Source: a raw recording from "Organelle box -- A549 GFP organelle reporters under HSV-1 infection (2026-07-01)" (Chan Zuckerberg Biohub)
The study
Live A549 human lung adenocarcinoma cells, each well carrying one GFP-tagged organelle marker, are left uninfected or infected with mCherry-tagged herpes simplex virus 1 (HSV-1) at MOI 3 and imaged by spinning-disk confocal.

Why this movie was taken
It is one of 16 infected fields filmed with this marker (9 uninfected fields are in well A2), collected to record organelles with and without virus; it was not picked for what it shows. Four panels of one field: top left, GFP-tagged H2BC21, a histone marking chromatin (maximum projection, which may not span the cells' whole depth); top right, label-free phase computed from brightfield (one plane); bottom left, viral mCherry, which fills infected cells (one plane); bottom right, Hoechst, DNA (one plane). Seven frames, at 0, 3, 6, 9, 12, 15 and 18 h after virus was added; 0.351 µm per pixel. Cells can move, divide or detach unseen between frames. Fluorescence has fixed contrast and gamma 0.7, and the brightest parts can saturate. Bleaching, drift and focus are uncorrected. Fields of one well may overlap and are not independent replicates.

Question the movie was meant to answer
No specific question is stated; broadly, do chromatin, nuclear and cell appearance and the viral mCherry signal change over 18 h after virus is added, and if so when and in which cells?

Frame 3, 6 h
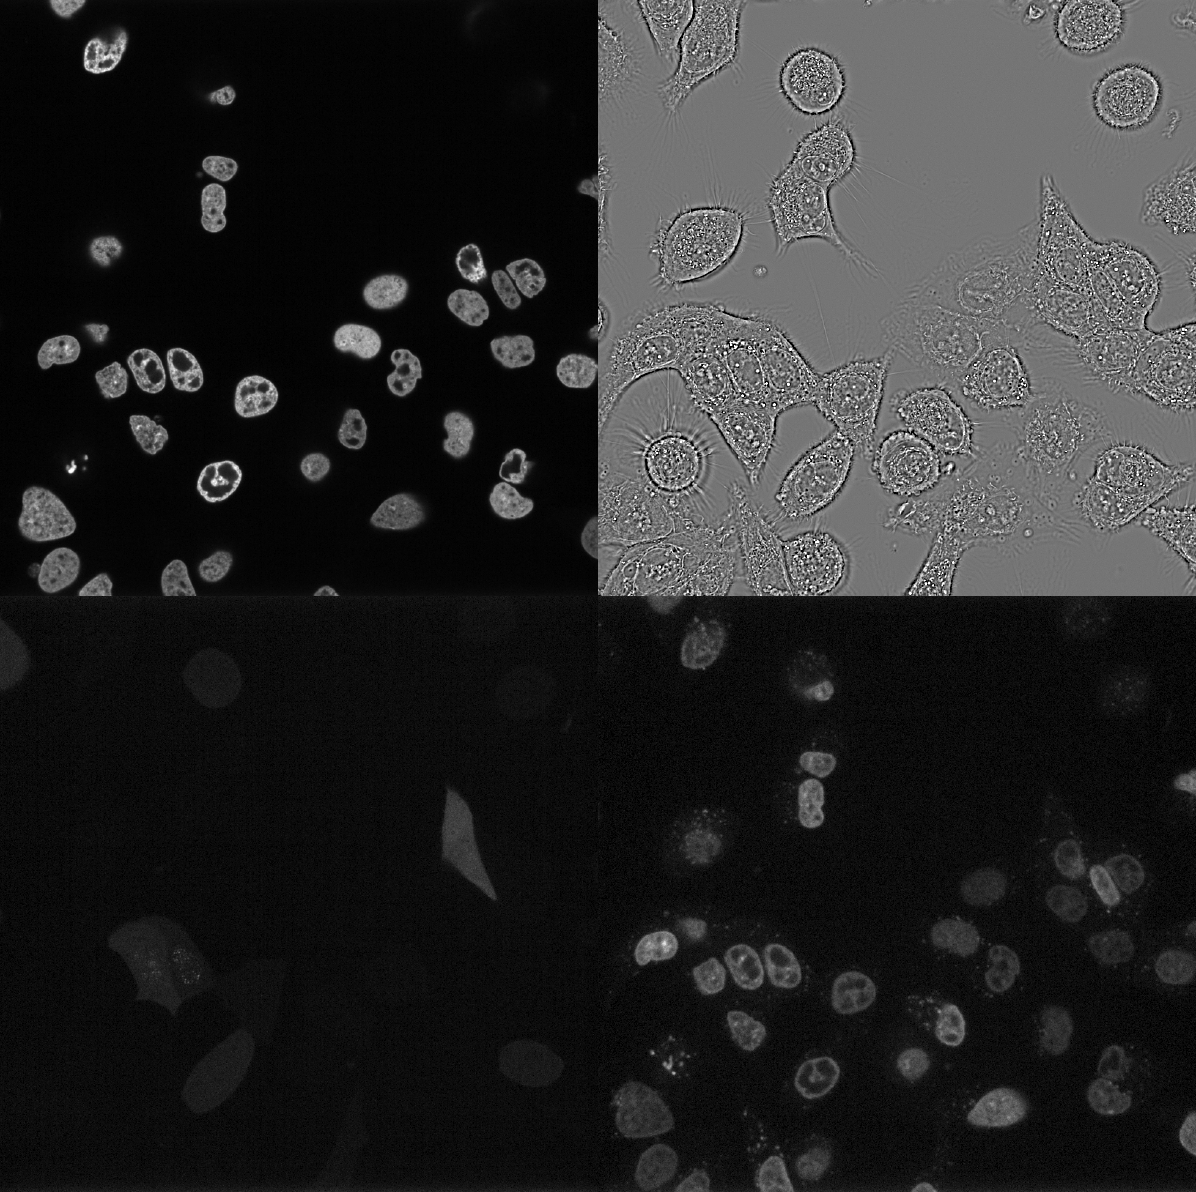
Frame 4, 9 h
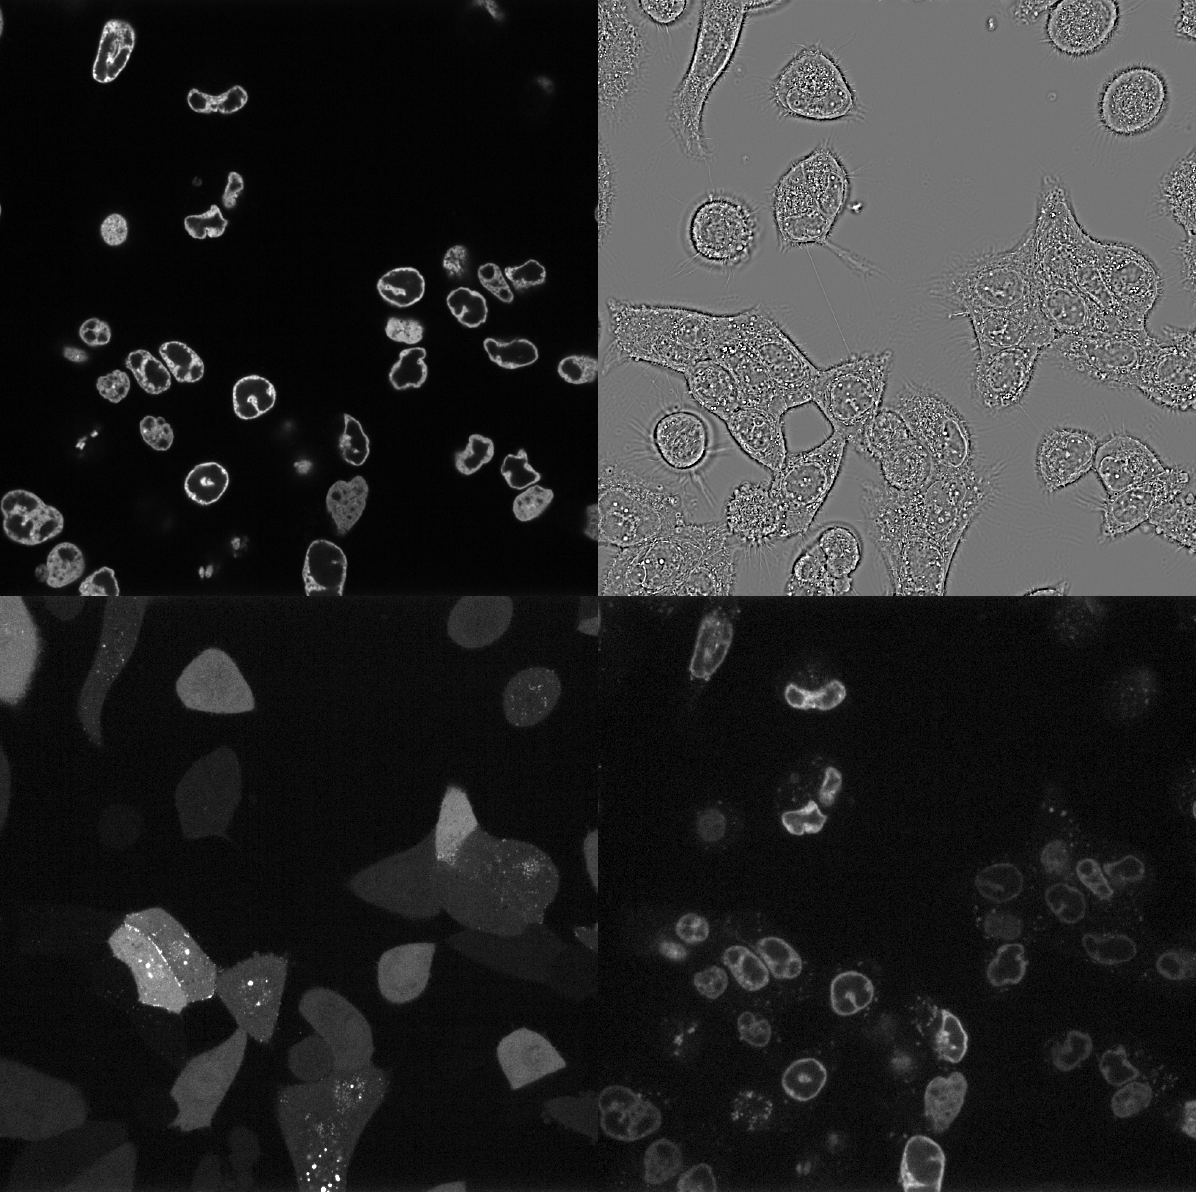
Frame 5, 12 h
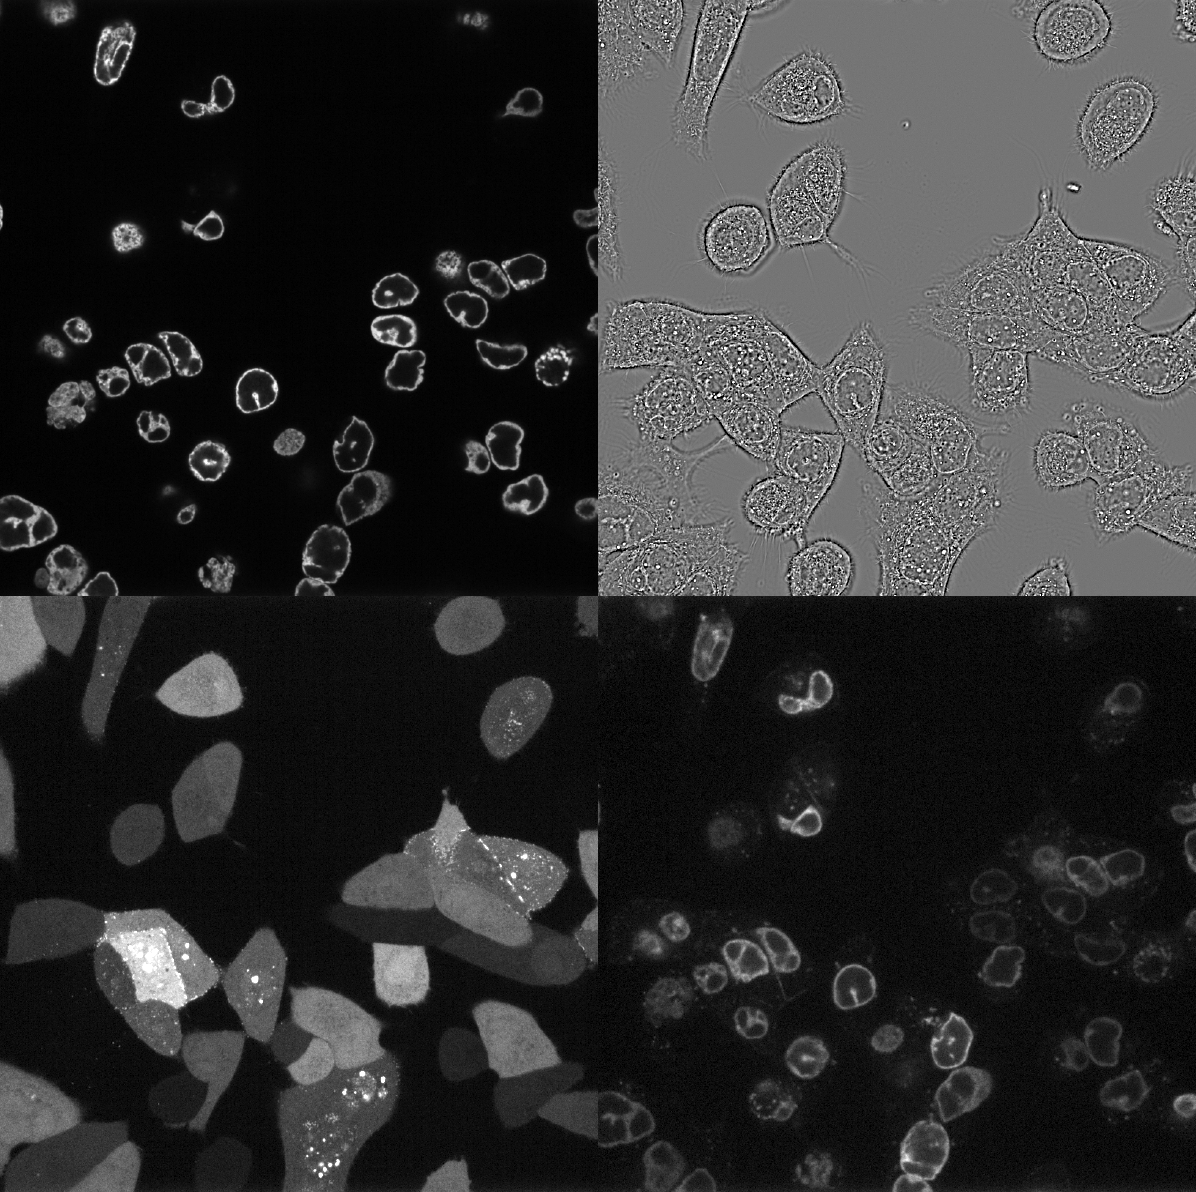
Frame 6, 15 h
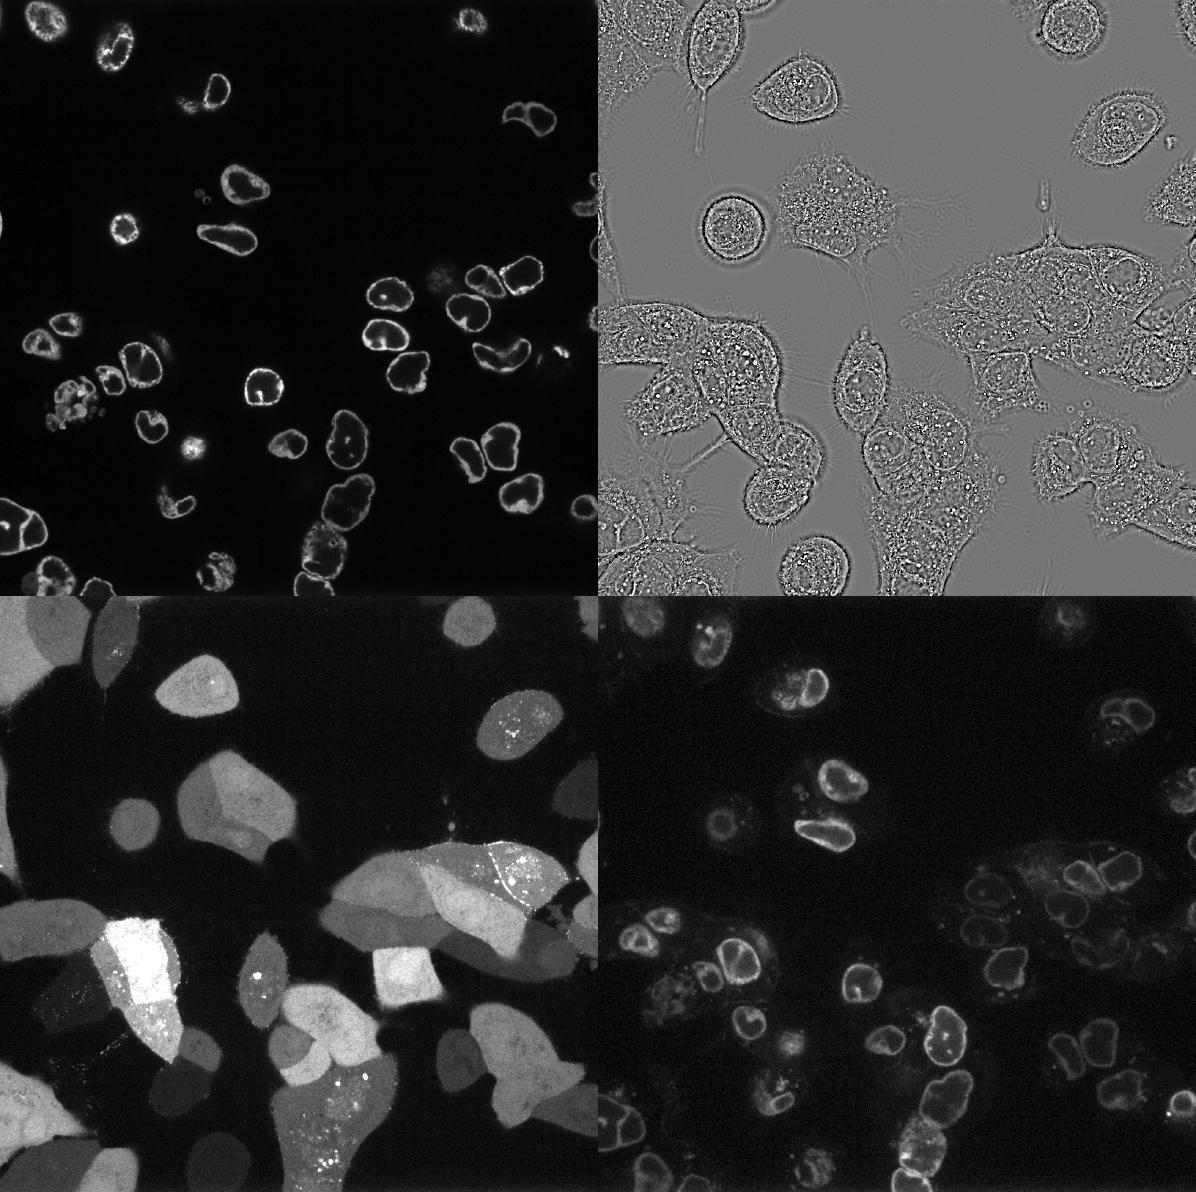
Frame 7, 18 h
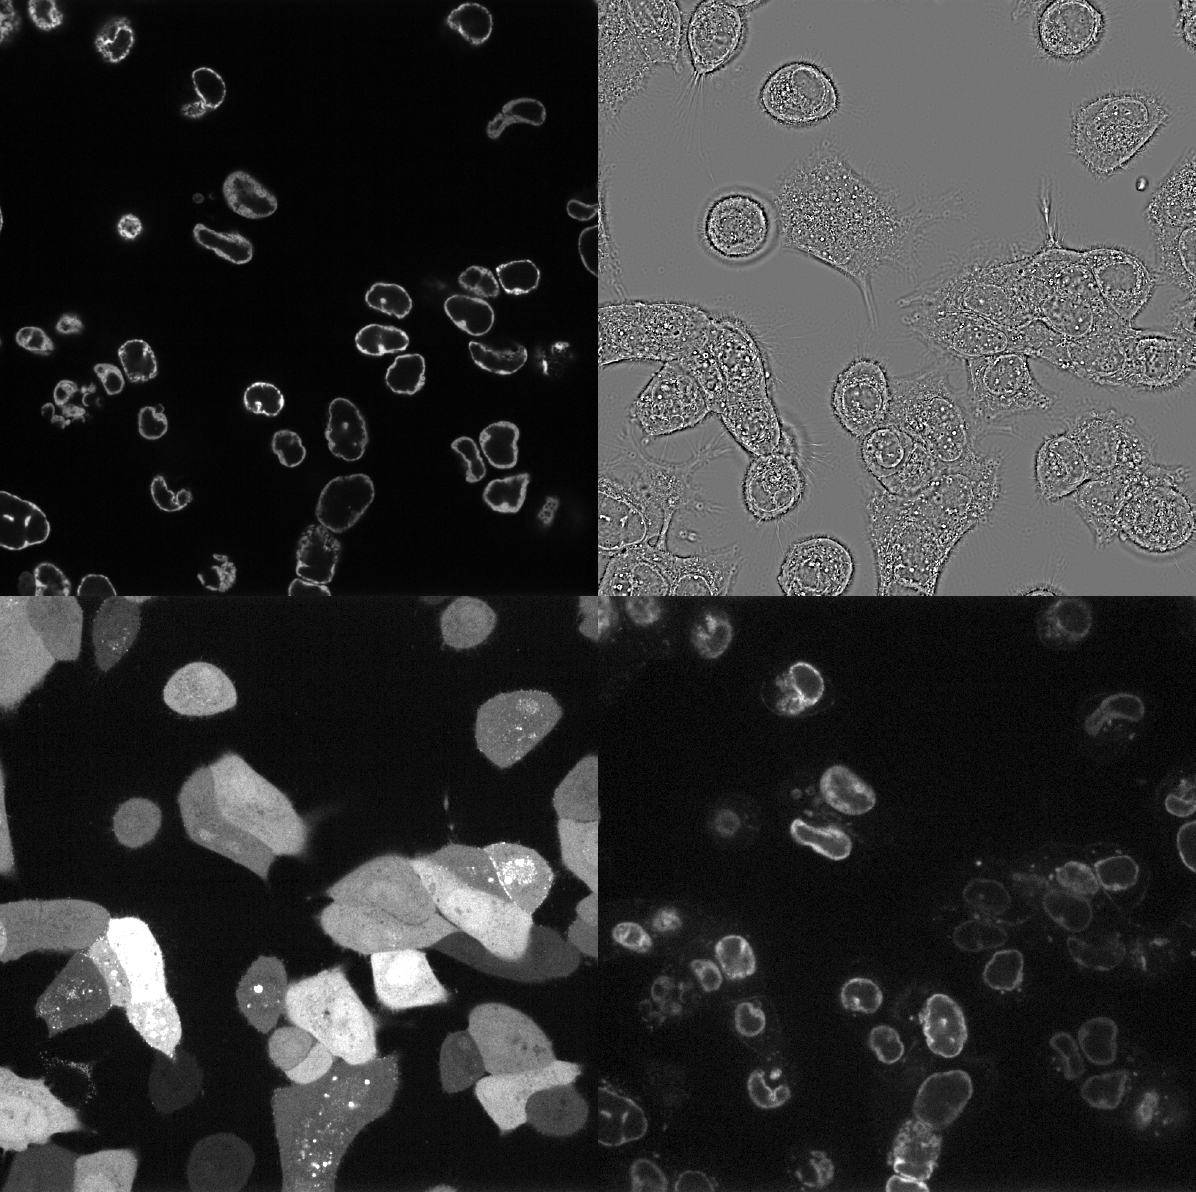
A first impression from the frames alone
Infected cells fall into punctate and smooth mCherry types. Some cells carry bright discrete mCherry bodies over moderate diffuse signal, while others fill smoothly and brightly with few or no bodies. The spindle and bottom-centre cells stay punctate and only moderately bright from 9 to 18 h, while smooth cells such as the square cell overtake them. The bright left cell is an exception, combining spots with very strong fill. This could reflect infection stage, aggregation, autophagic or lysosomal capture of mCherry, viral assembly sites, or co-infecting virus variants. The background says only that mCherry fills infected cells, so it does not explain two patterns.

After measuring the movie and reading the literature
Viral red spots sit inside infected nuclei
In three fields of one well, 10 of 36 followed nuclei already red 9 hours after herpesvirus was added showed three or more bright red bodies and 21 never showed more than one, and most of the brightest bodies overlie the nucleus; what the bodies are made of, and why cells differ, was not tested.

What could not be tested comes first: the construct is not named, no antibody stain exists, and mCherry is a single plane. The nature of the bodies and the cause of the difference are therefore inference.

What is seen: some infected cells carry bright mCherry bodies and others fill evenly. The named cells behave much as described. Bodies occur in 3 of 3 other infected fields, one overlapping the main field, and bright ones are absent from the one uninfected field and from 0-3 h in the main field. In three distinct fields, 36 nuclei lit at 9 h were followed to 18 h: 10 had three or more bodies, 21 never more than one, and 5 were between.

The first reader did not say where the bodies are. Of 292 bright detections 81% lie over the nucleus, which covers about 30% of the mCherry-positive area; counting weak dots too, 61% of 624 do. Composites with one-plane Hoechst place the large bodies inside the chromatin ring, in the cleared region, though the numerical preference for low chromatin is modest. The nuclear mask comes from a projected GFP image, so some bodies above or below the nucleus may be counted as nuclear. Projection cannot have created the bodies, since mCherry was not projected, but one plane can make a punctate cell look smooth.

Against the first reader's division: punctate cells are not significantly dimmer (p=0.13, or 0.39 without the overlapping field), some brighten to clipping, and body load is graded (small n). At 9 h the brightest nuclei were punctate most often, 4 of 8. Time since onset matters (10 of 36 early against 3 of 43 late, p=0.016), but early-lit smooth nuclei remain.

None of 53 nuclei without bodies when first scored later reached three; three reached two. Punctate nuclei were less stable: 7 of 15 still scored two or more at the end. Brightening and detection limits could explain both in part.

The best match in print is nuclear aggregation of fluorescent VP26 fusions in HSV-1 (PMC3432071). A mixture of capsid-tagged and free-red pseudorabies viruses gives the same pair of patterns (PMC3116869), and fusion stocks can be non-uniform (PMC4664988). A uniform virus with cell-dependent aggregation is somewhat better supported here than a mixture. This is a new case of a known kind; only the live per-cell time course was not found in print. Construct map, VP5/VP26 staining, mCherry stacks and plaque-cloned virus would decide.

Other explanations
1. Mixed virus population (about 30%). For: pattern matches a published two-virus mixture; smooth cells can have advanced chromatin margination. Against: graded load, no genotype.
2. Uniform virus, cell- or dose-dependent aggregation (about 45%). For: graded load; 4 of 8 nuclei in the brightest 9 h bin had 3 or more bodies; early-lit nuclei more often punctate, 10 of 36 vs 3 of 43, p=0.016. Against: square and similar bright cells show none.
3. Time since onset alone (about 10%). For: the same 10 of 36 vs 3 of 43; late cells had less time. Against: 21 of 36 lit by 9 h never exceeded one body by 18 h.
4. Single plane, detection limit or saturation (about 10% as main cause, certain contributor). mCherry is one plane, so bodies off-plane are missed; the threshold scales with diffuse signal; clipped cells hide bodies. Against: unsaturated neighbours differ strongly at 9 h.
5. Lysosome or autophagosome capture (under 10% for bright bodies). Against: nuclear position. Not excluded for cytoplasmic dots.
6. Free mCherry entering nuclear condensates (about 10-15%). Not testable here.
7. Autofluorescence or camera artefact: excluded for bright bodies by the control field and 0-3 h.

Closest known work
Nearest: PMC3432071 (opened in passages). HSV-1 VP26 fusions form nuclear aggregates of capsid proteins in a fraction of infected cells (one GFP strain 25% at 6 h, 70% at 10 h, 10 PFU/cell), depending on tag, cell type and stage; mRFP aggregates least. Same: bright nuclear bodies in some cells. Differs: known construct, mainly fixed cells. Left as new: only the live per-cell time course.
PMC4664988 (opened): fluorescent VP26 fusions including mCherry in pseudorabies virus, aggregates called assemblons, mixed plaque types. Differs: another virus, fixed 6 h.
PMC3116869 (opened): VP26-mRFP punctate nuclei, dTomato-filled cells, dual infection with both kinds of reporter. Same pair of patterns; differs: pseudorabies virus, known mixture, neurons.
PMC5977239 (opened): some earlier fluorescent VP26 viruses reverted to non-fluorescent forms. Differs: loss of colour.
PMC7948757 (opened): HSV-1 live staging with ICP0, gC and VP26 tags; differences between cells known. Differs: other tags, not these classes.
PMC12262588, PMC8123221 (abstract openings only): HSV-1 nuclear condensates.

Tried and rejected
99th-percentile/median score seemed bimodal but picked up bright neighbours; replaced by local maxima with a ring background. Diffuse level as class separator: not significant. The idea that the brightest cells lack bodies was contradicted by 4 of 8 in the top 9 h bin and dropped. Merging of fine dots into fewer large bodies is by eye only; tracked counts do not fall consistently (e.g. 2,6,3,5 and 2,5,6,7). Tracking failed in a check, partly in a check, and was rerun in a check. Only nuclei followed in all four frames were used (86 of 128 at 9 h without B_2_5). No blind manual scoring.

